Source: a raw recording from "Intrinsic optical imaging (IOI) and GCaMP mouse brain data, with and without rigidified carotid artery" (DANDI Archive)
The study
The authors stiffen the right common carotid artery of adult mice with calcium chloride, or apply saline as a sham, and express GCaMP6s in neurons with an intravenous virus. Weeks later they image calcium and haemoglobin together through the intact skull in awake mice, to study how neurovascular coupling varies between cortical areas and whether a stiff carotid alters it or resting-state connectivity.

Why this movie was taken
It is one recording of many, not chosen for what it shows. Male mouse M34, CaCl2-treated, about 3 weeks after surgery, head-fixed on a treadmill, no stimulus. Both hemispheres of dorsal cortex, front at top; left and right may be mirrored. Left: GCaMP6s fluorescence. Middle: its change (brighter = more calcium; extra blood also dims it), -8.2 to +37.3%. Right: change in reflected 535 nm light (darker = more haemoglobin), -4.8 to +5.1%. Changes are relative to each pixel's median in the clip, smoothed, without motion or haemodynamic correction. The clip covers 0 to 59.67 s in 180 frames, about 0.33 s apart, each averaging 5 raw frames. Treadmill movement is flagged at 19.9-22.7 and 30.3-46.5 s (may include about 1 s either side). Interpolated columns make fine vessels look broken. No spatial scale.

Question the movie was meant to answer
How do calcium and haemoglobin signals vary over time and across the cortex during rest and spontaneous movement, and how do they relate to each other?

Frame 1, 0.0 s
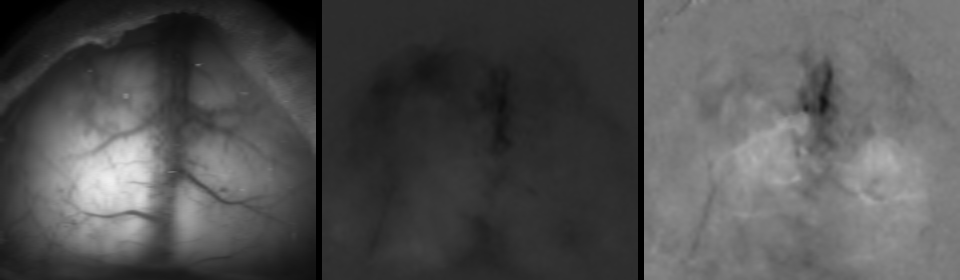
Neurons across both hemispheres of this mouse's dorsal cortex are being watched together with the blood that supplies them. GCaMP6s fluoresces more when spiking and synaptic input raise calcium, so each pixel sums cell bodies and neuropil from many neurons. Pial arteries, the veins draining toward the midline sinus and the capillaries beneath hold the haemoglobin that absorbs 535 nm light. In neurovascular coupling, known from other work, active neurons, interneurons and astrocytes signal arterioles to dilate, and blood volume rises about a second or two later. Running adds arousal, with noradrenaline and acetylcholine acting on both neurons and vessels. The recording probes how tightly the two signals track each other here, weeks after one carotid was stiffened; a single animal cannot show what stiffening does.

The mouse is not moving, and cortical calcium sits close to its clip median, with no active patch. Haemoglobin is less even: medial parietal cortex holds less blood than its clip median on both sides, roughly symmetrically, while vessels along the anterior midline hold more. GCaMP6s is dim along that same midline strip, so absorption by blood probably explains the dip better than neuronal silence. The clip median includes about 19 s flagged as movement, so the paler parietal patches may simply be this cortex's resting blood volume.

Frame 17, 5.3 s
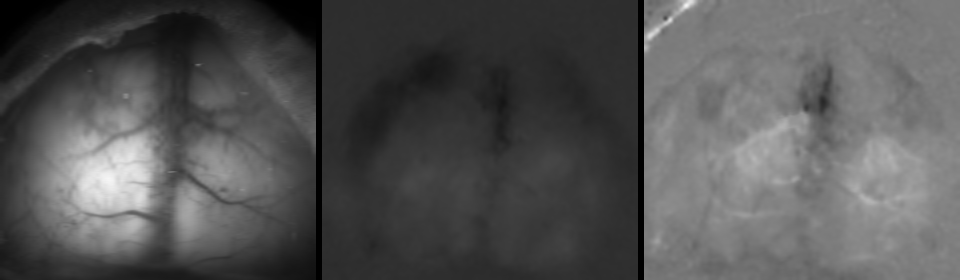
Resting cortex is producing brief, weak bouts of calcium activity that move between regions, as expected of spontaneous activity in an awake, still mouse. Neurons in anterolateral cortex of one hemisphere, probably sensorimotor, begin to brighten at about 1 s, peak as a small patch at 1.7 to 2.0 s and are back down by 2.7 s. Haemoglobin rises around the same region, peaks at about 2.7 s, then eases. That lag of about a second fits neurovascular coupling, though the area already held slightly more blood at the start, so one pairing is only suggestive.

The same anterolateral neurons then drop to about 4% below median at 3.0 s, just before posterior cortex brightens on both sides from 3.3 s. The posterior rise peaks near 5% at 3.7 to 4.0 s and has largely gone by 4.3 s, and a weaker, broad parietal rise follows at 5.3 s. Shared thalamic or callosal input could link the two hemispheres. Anterolateral haemoglobin is clearing during the dip, so a pause in spiking explains it better than absorption.

The low-blood parietal patches and blood-rich anterior midline persist throughout, as a steady resting level would.

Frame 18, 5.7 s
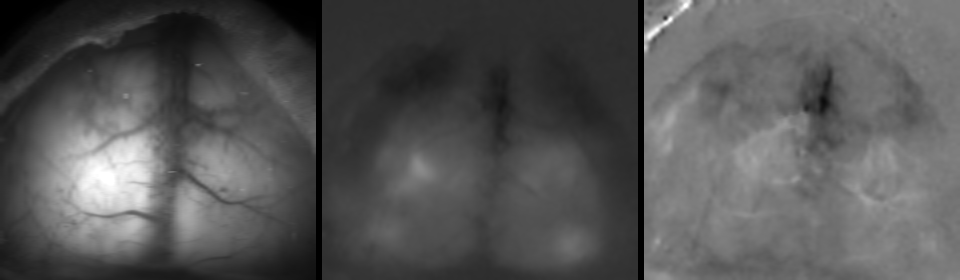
Neurons across posterior and parietal cortex of both hemispheres have become active together within about a third of a second, turning the weak rise at 5.3 s into a clear, still spontaneous, bout. Calcium climbs broadly on both sides, with a sharper focus in one hemisphere's parietal, probably somatosensory, cortex at roughly 15% above median. Smaller foci appear in posterolateral cortex on both sides, probably visual areas, the stronger one opposite the parietal focus. Such a fast, near-simultaneous rise suggests shared drive, from thalamus or neuromodulators, with local recurrent excitation sharpening each focus; at this frame rate no direction of spread can be resolved.

Haemoglobin steps up in the same frame over most of the dorsal cortex, by a similar small amount in anterolateral cortex, where calcium stays low, along the anterior midline and in parietal cortex, where the pale patches fade. A step this fast and widespread is too early and too broad to be local coupling to this bout. A brief systemic pulse of pressure or arousal, or a slight movement, is likelier.

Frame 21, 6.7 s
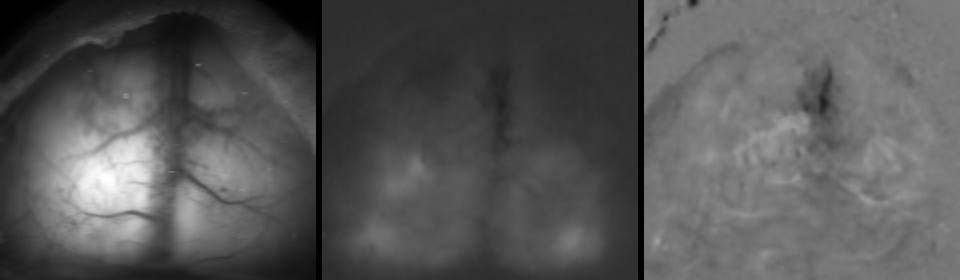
The bout passes its peak and begins to fade, faster in parietal than in posterolateral, probably visual, cortex. Calcium in the one-sided parietal focus peaks above 20% at 6.0 s. Neurons lateral and posterior to it brighten by 6.3 s, consistent with short-range spread or slightly later recruitment of neighbouring somatosensory cortex. By 6.7 s the focus has lost nearly half its height, while the broad bilateral rise still stands at well over half of its peak. Because GCaMP6s lags spiking by several hundred milliseconds, firing in the focus had probably dropped by about 6.3 s. The posterolateral foci hold most of their signal on both sides, so the regions are not simply following one shared drive.

Anterior and midline haemoglobin returns toward its starting level, but parietal blood volume stays raised, with tissue between the parietal vessels still losing its paleness on both sides. A parietal rise that outlasts the cortex-wide step fits a small functional hyperaemia on top of it, although the two began almost together.

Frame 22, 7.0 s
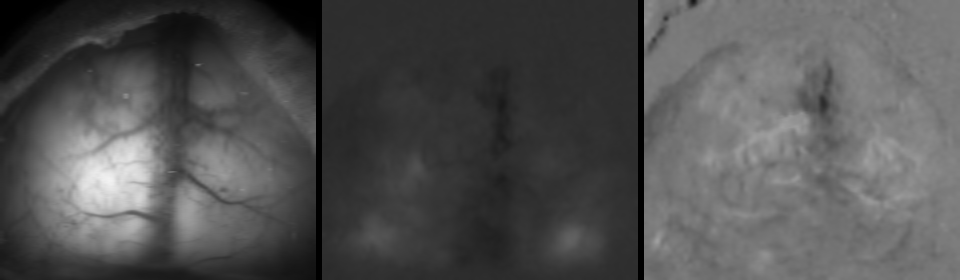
The broad part of the bout ends now, leaving posterolateral, probably visual, cortex as the main active region on both sides. Calcium drops across parietal and posterior cortex of both hemispheres within a third of a second, reaching about median or slightly below along the posterior midline, probably in retrosplenial cortex. The one-sided parietal focus shrinks to a faint remnant. The posterolateral foci dim too but still stand out from their surroundings, so their neurons are either still being driven or calcium is clearing from a higher peak. The near-simultaneous fall suggests that a shared drive was withdrawn. It is steep for an indicator as slow as GCaMP6s, so ongoing spiking may have paused below its resting rate as well.

Haemoglobin hardly changes between these two moments, so absorption by blood is unlikely to explain the drop. Parietal blood volume is nevertheless at its highest of the bout, about 1% darker than beforehand and deepest around the focus a second after its calcium peak. A small local hyperaemia has therefore probably followed the neurons.

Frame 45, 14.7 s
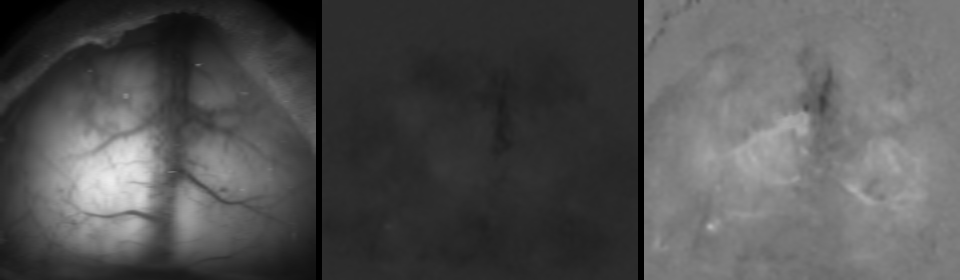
The cortex goes quiet after the bout, and parietal blood volume settles back to its low resting level. The posterolateral foci have largely faded by 8.3 s, as expected if spiking stopped and the GCaMP6s signal decayed. Parietal haemoglobin drains over about two seconds, with the tissue pale again between 8.3 and 9.3 s, slowest around the former focus. The small hyperaemia thus outlasted the calcium by one to two seconds, as coupling predicts, although it started with a cortex-wide step.

Since the mouse is still, only faint, brief calcium rises follow, such as one in the frontolateral cortex of one hemisphere at 9.7 s. That same anterolateral region drops to about 5% below median at 13.3 s, with a weaker dip in the opposite hemisphere, and recovers by 14.7 s. As it dips, parietal and posterior neurons on both sides rise weakly, by about 2% at 13.7 to 14.0 s. Anterolateral haemoglobin barely changes and the brain does not measurably shift, so a brief pause in local spiking, opposed to the posterior rise, is the likeliest reading.

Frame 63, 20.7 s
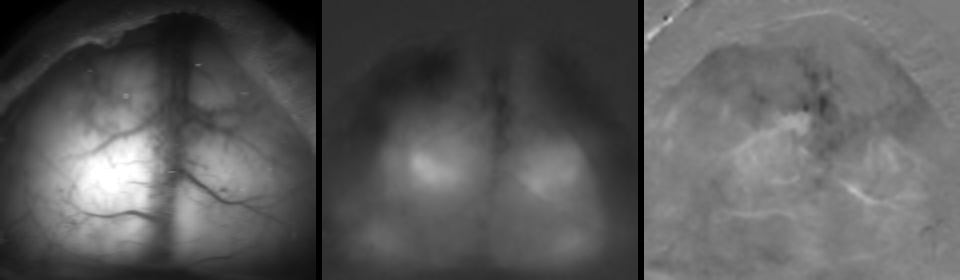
The mouse's cortex switches from rest into a locomotion-related state, and neurons across parietal and posterior cortex of both hemispheres become active together. For about five seconds calcium stays near median. Then, between 19.7 and 20.7 s, around the start of flagged movement, it climbs broadly, with paired parietal foci reaching roughly 20% and weaker posterolateral, probably visual, ones. The parietal foci may be limb or trunk somatosensory cortex, driven by self-generated touch and proprioception. The breadth fits added arousal, with noradrenaline and acetylcholine raising excitability. Unlike the earlier bout, the parietal response is clearly bilateral.

Anterolateral signal instead falls 1 to 3% below median, starting faintly in one hemisphere at 19.7 s and then on both sides. Haemoglobin there hardly changes, and the same region dipped at 13.3 s without movement just as posterior cortex rose. Reduced spiking is therefore likelier than absorption or displacement.

Parietal tissue loses some paleness by 20.7 s, so blood volume may be starting to rise, too early to show the full vascular response.

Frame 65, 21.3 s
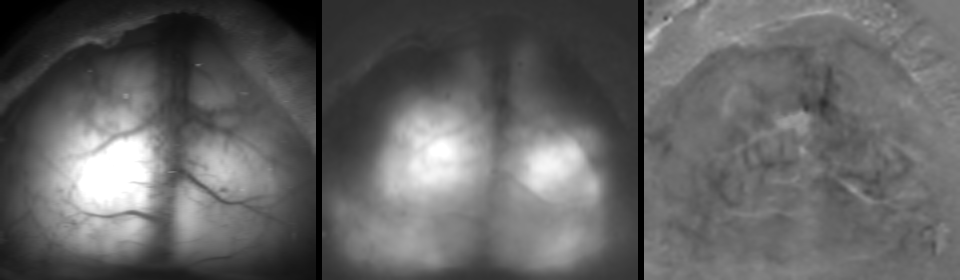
Running now recruits parietal cortex strongly on both sides, and blood volume is beginning to follow. Calcium in the paired medial parietal foci jumps to about 30% above median by 21.0 s and spreads into surrounding and more lateral parietal cortex. Posterior and posterolateral, probably visual, neurons climb more slowly, to about 20% at 21.3 s. Limb feedback and local recurrent excitation could drive the parietal lead, with arousal recruiting the rest, but spread and separate inputs cannot be told apart. The anterolateral dip gives way to a rise of a few percent without local blood clearance, so absorption is a weak explanation for it.

Within the active parietal tissue, fine vessels turn darker by 21.3 s while larger pial vessels stay pale, as expected if small arterioles dilate before draining veins fill. This comes about a second after calcium began climbing, consistent with neurovascular coupling, though movement can also sharpen vessel edges. Added haemoglobin would dim GCaMP6s, so the calcium surge is not a blood artefact.

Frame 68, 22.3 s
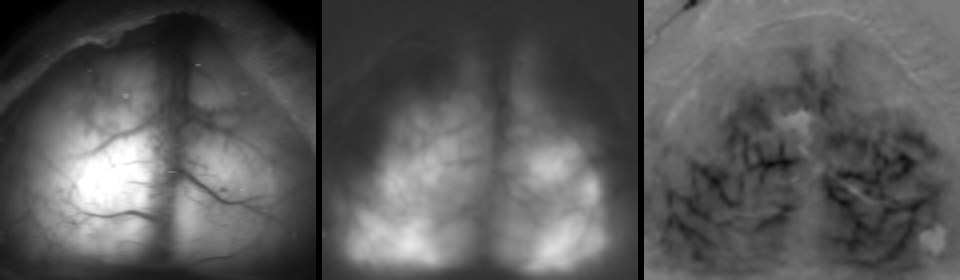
Functional hyperaemia now takes hold as the neural response to running moves backward and begins to subside. The parietal foci still hold at 21.7 s, when posterolateral, probably visual, neurons make their main surge on both sides, to about 35%. Visual flow or locomotor gain could drive it. Parietal calcium then falls from 22.0 s, more in one hemisphere, with posterolateral calcium easing by 22.3 s, although movement is still flagged. The initial drive has probably waned.

A branching network of fine vessels, probably dilating arterioles, fills with haemoglobin across parietal and then posterolateral cortex, reaching medial frontal areas where calcium rose less. Measured at half-rise, parietal blood trails its calcium by about 0.6 s and posterolateral blood by about 0.8 s. Both regions thus respond with a similar short lag, in the order in which their neurons rose, as local coupling predicts. Vessel shadows sharpen in the GCaMP6s map, so absorption exaggerates the calcium decline, but by only about two or three percentage points out of a fall of some fifteen.

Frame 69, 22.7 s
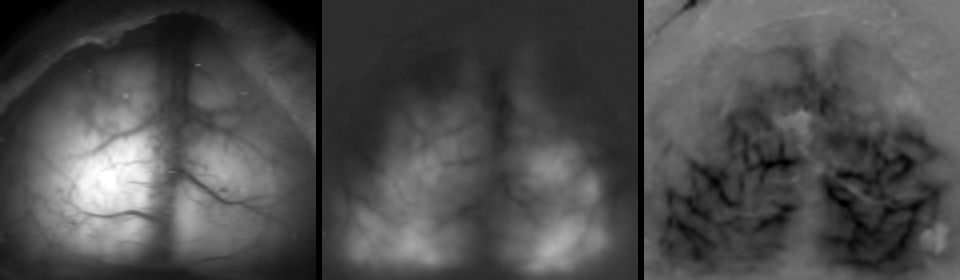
Neurons across both hemispheres are losing their running-related drive while the blood response keeps building, so the two signals now move in opposite directions. Within a third of a second calcium falls throughout parietal and posterior cortex, nearing median along the posterior midline, probably in retrosplenial cortex. Parietal cortex on one side keeps a clear focus while its counterpart fades to a weak, diffuse rise, and posterolateral, probably visual, neurons stay most active despite dimming. The fall comes as the movement flag ends, so withdrawal of arousal and limb feedback is likely, with GCaMP6s decay trailing the spiking.

Fine vessels darken further and the tissue between them follows, as expected if arterioles keep dilating and capillary blood volume grows after spiking wanes. Larger pial vessels remain pale, so no venous filling is evident. Haemoglobin absorption sharpens the vessel shadows in the calcium map, but its small added change between vessels probably cannot account for so large a drop.

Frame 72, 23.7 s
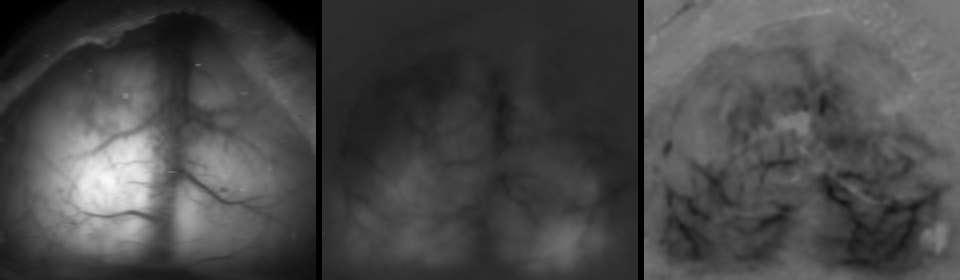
The cortex leaves its running-related state, and the blood response passes its peak soon after the neural one. Calcium falls across both hemispheres, fastest by 23.0 s and then more slowly, as expected if spiking has largely stopped and GCaMP6s is still decaying. The remaining one-sided parietal focus dissolves by 23.3 s, leaving posterolateral, probably visual, cortex weakly active, mainly in one hemisphere.

Fine vessels are fullest at 22.7 s in parietal cortex and at 23.0 s in posterolateral cortex, then pale as haemoglobin leaves, more slowly in posterolateral cortex. Calcium in both had peaked near 21.7 s, so blood peaks about 1.0 to 1.3 s later. The posterolateral delay matches calcium that rose and fell later there, which supports local coupling over a purely global vascular response. Arterioles are probably regaining tone, while larger pial vessels still show no filling.

Because calcium keeps falling as parietal blood recedes, absorption cannot be driving its late decline there. Anterolateral signal in one hemisphere dips below median again as haemoglobin darkens slightly, so absorption may contribute to that dip.

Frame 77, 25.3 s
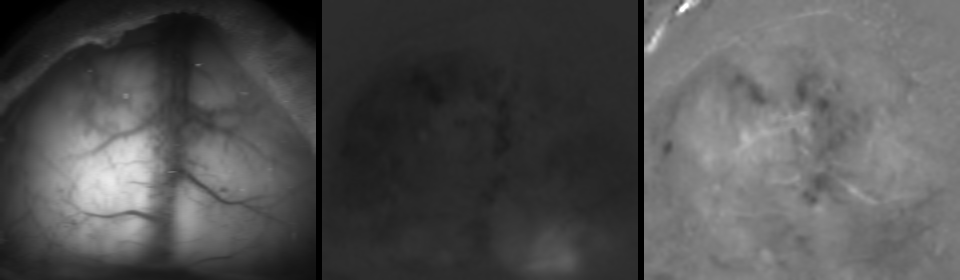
Functional hyperaemia fades as vascular tone recovers, leaving one posterolateral, probably visual, area active. Parietal vessels have already lost about half their extra haemoglobin by 24.0 s, reach median by 24.7 s, and the tissue is pale again by 25.3 s, so arterioles have probably constricted back toward rest. Haemoglobin lingers in the hemisphere whose posterolateral neurons remain active, and some excess is still there at 25.3 s, which fits local coupling.

Calcium settles to median or slightly below elsewhere, including a brief posterior midline dip at 24.0 to 24.3 s, probably retrosplenial. The posterolateral focus fades until 24.7 s, then brightens modestly and shifts posteriorly at 25.0 s. That rebound suggests renewed spiking, although clearing blood may add a little; no new hyperaemia is visible yet.

Lateral frontal calcium in one hemisphere stays low as most of its tissue pales, weakening absorption as the explanation. Blood remains slightly raised in medial frontal cortex and near the midline sinus; slow venous drainage is possible.

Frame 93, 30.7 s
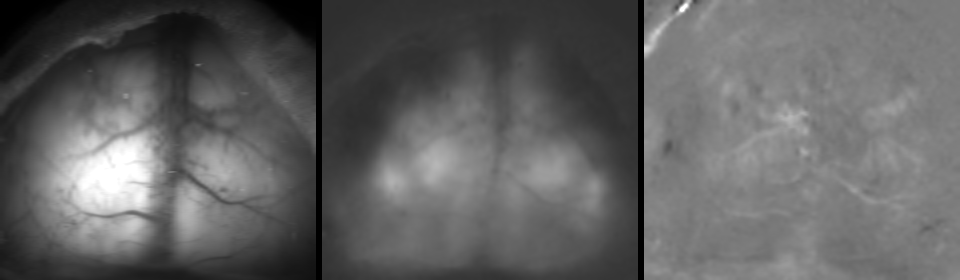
The mouse's cortex returns to rest, then enters a second locomotor state. Posterolateral calcium on one side, still raised at 25.3 s, is nearly gone by 26.3 s. Haemoglobin darkens again over that same spot, peaks at 26.0 s and has largely cleared by 27.0 s. This local hyperaemia, a second after the rebound at 25.0 s, probably answers it. A weak bilateral medial-posterior rise appears at 27.0 s and is gone by 28.0 s. The former posterolateral focus then dips below median at 27.7 to 29.0 s without matching haemoglobin, so reduced spiking is likelier than absorption.

Posterior midline neurons rise weakly from about 29.7 s, slightly before the movement flag. By 30.7 s neurons brighten across both hemispheres, with medial and lateral parietal foci on each side at very roughly 20%. The paired lateral foci may be another somatosensory field, perhaps whisker or face. Medial frontal cortex joins in, fitting broad arousal plus motor drive, while anterolateral signal stays near median. Parietal vessels remain pale, so hyperaemia has not yet clearly followed; the earlier medial frontal blood excess has largely cleared.

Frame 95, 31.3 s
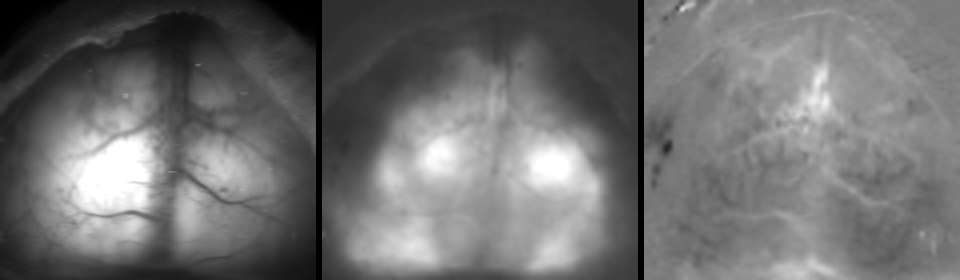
Running drives parietal and visual cortex harder on both sides, and the blood response is just starting. The lateral parietal foci nearly matched the medial pair at 30.7 s, but the medial pair pulls ahead by 31.0 s and exceeds 35% above median at 31.3 s. Limb feedback may thus be outweighing whisker or face input. Posterolateral, probably visual, neurons make their main jump by 31.0 s and keep rising at 31.3 s, following parietal cortex more closely than in the first run. Retrosplenial cortex rises less, and anterolateral signal gains only a few percent.

Fine parietal vessels darken at 31.3 s while large pial vessels stay pale, repeating the earlier sequence and probably marking arteriolar dilation within a second of the calcium rise.

Along the anterior midline, reflectance and GCaMP6s both brighten beside the sinus, as expected if less blood absorbs there. In other awake mice, draining and meningeal veins near the sagittal sinus lose haemoglobin at locomotion onset (PMC11931294). The first run showed no such strip, so this is tentative. The brain shifts only minutely, so displacement in the imaging plane is unlikely to explain it all, but tilt or depth change remains possible.

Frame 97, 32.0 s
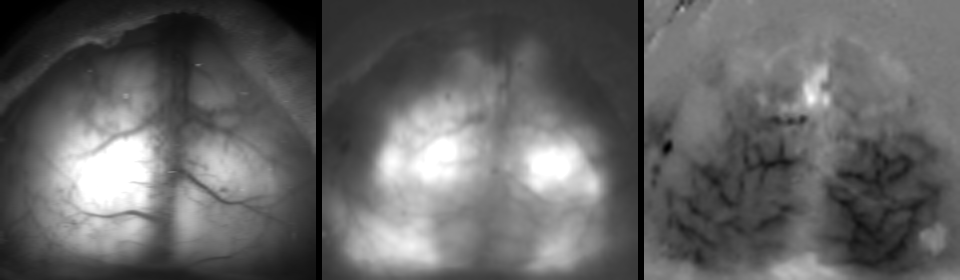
Functional hyperaemia now sweeps across parietal and posterior cortex of both hemispheres while running keeps parietal neurons active, so this time blood rises on top of sustained calcium. The medial parietal foci widen and reach at least 37%, the top of the displayed range, so their true peak cannot be read. In one hemisphere the lateral focus strengthens beside its medial partner, suggesting that limb feedback and recurrent excitation persist. Posterolateral, probably visual, neurons stay bright, but calcium eases along the posterior midline.

Fine branching vessels fill sharply by 31.7 s and further by 32.0 s, in much the same pattern as the first run, as expected if the same arterioles dilate. Intervening tissue darkens too, probably as capillary volume grows. Measured at half-rise, blood trails calcium by about 1.0 s in parietal cortex and 0.8 s in visual and 1.1 s in posteromedial cortex. The similar lags suggest that each region fills about a second after its own neurons. Posteromedial cortex fills well for its modest calcium, so conducted dilation or arousal may still extend the response.

Large pial veins still show no clear filling. Lateral frontal tissue gains little blood, in keeping with its small calcium rise.

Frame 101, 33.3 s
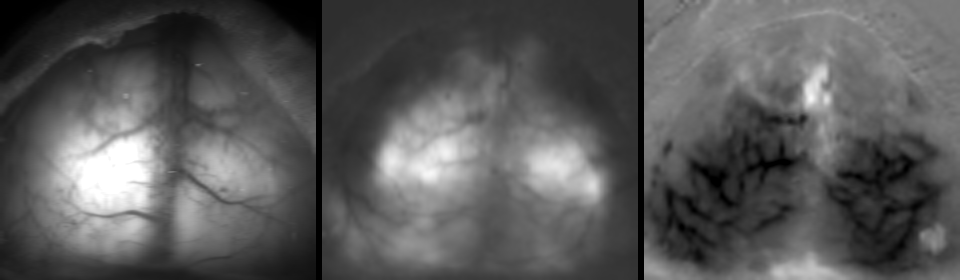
Running continues, but the cortex settles from its onset surge into weaker activity as functional hyperaemia reaches its first peak. Posterolateral, probably visual, neurons lose calcium first, dimming from 31.7 s in one hemisphere and 32.3 s in the other, to a modest rise by 33.3 s. The medial parietal foci shrink next, and in one hemisphere the focus breaks into smaller spots. The lateral parietal foci hold until about 33.0 s and come to match the medial ones, so whisker or face input, if these are those fields, may outlast the limb drive. Adaptation, inhibition or waning arousal could explain the decline without the mouse stopping.

Branching fine vessels and the tissue between them darken to a maximum at about 33.0 s, in medial and lateral parietal cortex and, in one hemisphere, nearly as much in visual cortex. Lateral parietal filling follows its calcium rise by about a second, which supports local coupling. Visual cortex fills as its calcium falls, so absorption, which sharpens vessel shadows in the calcium map, exaggerates the decline. The added blood amounts to only a few percent, too little for a calcium fall of fifteen to twenty points.

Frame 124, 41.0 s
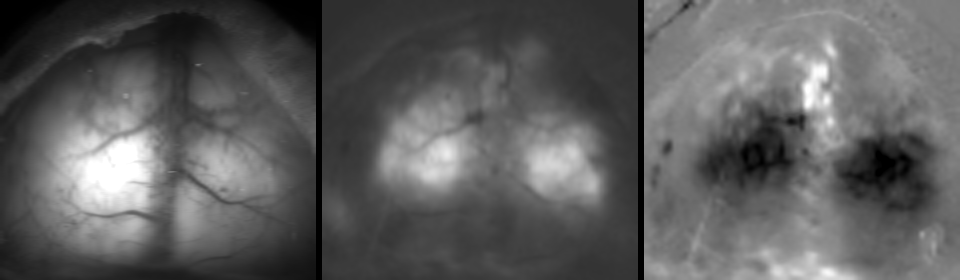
Running becomes sustained, and the system moves from a broad onset burst to a steady state centred on parietal cortex. Parietal neurons stay active on both sides, with medial and lateral foci merging into broad patches, probably under continuing limb and whisker or face input. Posterolateral, probably visual, calcium fades to about 5% above median by 38.3 s, a fifth or less of its onset peak, so movement alone does not keep those areas strongly driven.

Haemoglobin drains from posterior cortex by about 35 s, soon after its neurons quieten. Parietal cortex loses part of its extra blood between 33.3 and 35.3 s, after a calcium dip there and during a brief paling that also includes frontal cortex. Measured against frontal tissue, the parietal excess hardly falls, so local coupling to continued activity is not clearly broken. It deepens again within a second of a calcium high at about 35.3 s and grows to a plateau at 38 to 41 s. Darkening now fills the tissue between vessels, probably as capillary and venular volume grows. Frontal tissue in one hemisphere pales, perhaps through constriction.

One parietal focus peaks at 37.3 s and dims by 39.7 s as blood deepens, so absorption exaggerates that decline slightly.

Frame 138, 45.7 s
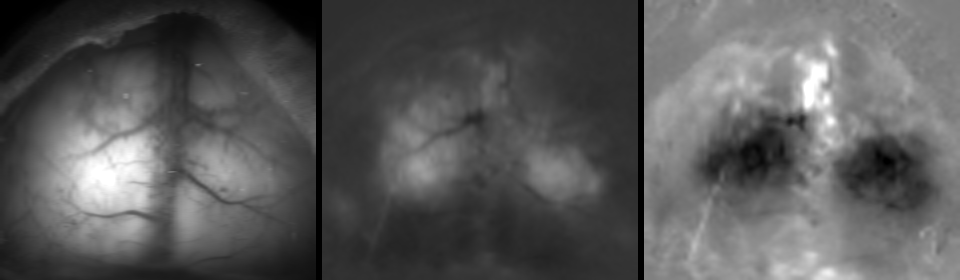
Parietal neurons gradually lose part of their running-related drive late in the bout, while the tissue they activated stays filled with blood. Medial parietal calcium dips on both sides at 41.7 s, rebounds at 42.7 s to about 27 to 29%, then fades, leaving patches still about 14% above median at 45.7 s. Waning limb feedback or arousal is likely, perhaps as the mouse slows; running may already have stopped, since the flag's end is padded by about a second.

Haemoglobin over parietal cortex fluctuates, deepest at 41.7 s, paler at 42.7 s, deeper again by 43.3 to 44.0 s and paler at 45.0 s. Frontal and visual cortex, where calcium is low, swing together with it and by similar amounts. These swings are therefore mostly a cortex-wide vascular or arousal rhythm, or slight movement, riding on a steady parietal hyperaemia, rather than parietal coupling cycle by cycle. At under about 1% they can account for only a small part of the calcium dip at 41.7 s, and they cannot explain the later decline, because calcium does not recover when blood thins at 45.0 s.

Posterior midline, probably retrosplenial, calcium falls back to about median by 45.7 s without added haemoglobin, so reduced spiking is likelier there.

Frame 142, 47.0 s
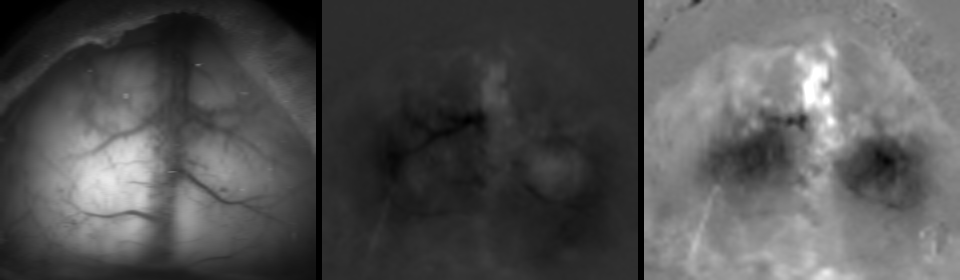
Parietal neurons now lose their running-related drive on both sides, and the blood they recruited starts to recede about half a second later. In one hemisphere medial and lateral calcium fades together, reaching median or below by 46.7 to 47.0 s. The opposite focus stays compact and active until 46.3 s, then dims to a faint remnant. The fall straddles the flag's end at 46.5 s, so stopping probably withdraws limb feedback and arousal, with GCaMP6s decay trailing the spiking.

Haemoglobin stays deep at 46.0 s, then thins, more in the hemisphere that went quiet first and less around the longer-lasting focus. That asymmetry supports local coupling. Because blood thins as calcium falls, absorption cannot drive the collapse, though residual blood may deepen the sub-median dip around the large pial vessel, where the haemoglobin map darkens clearly only at its midline end.

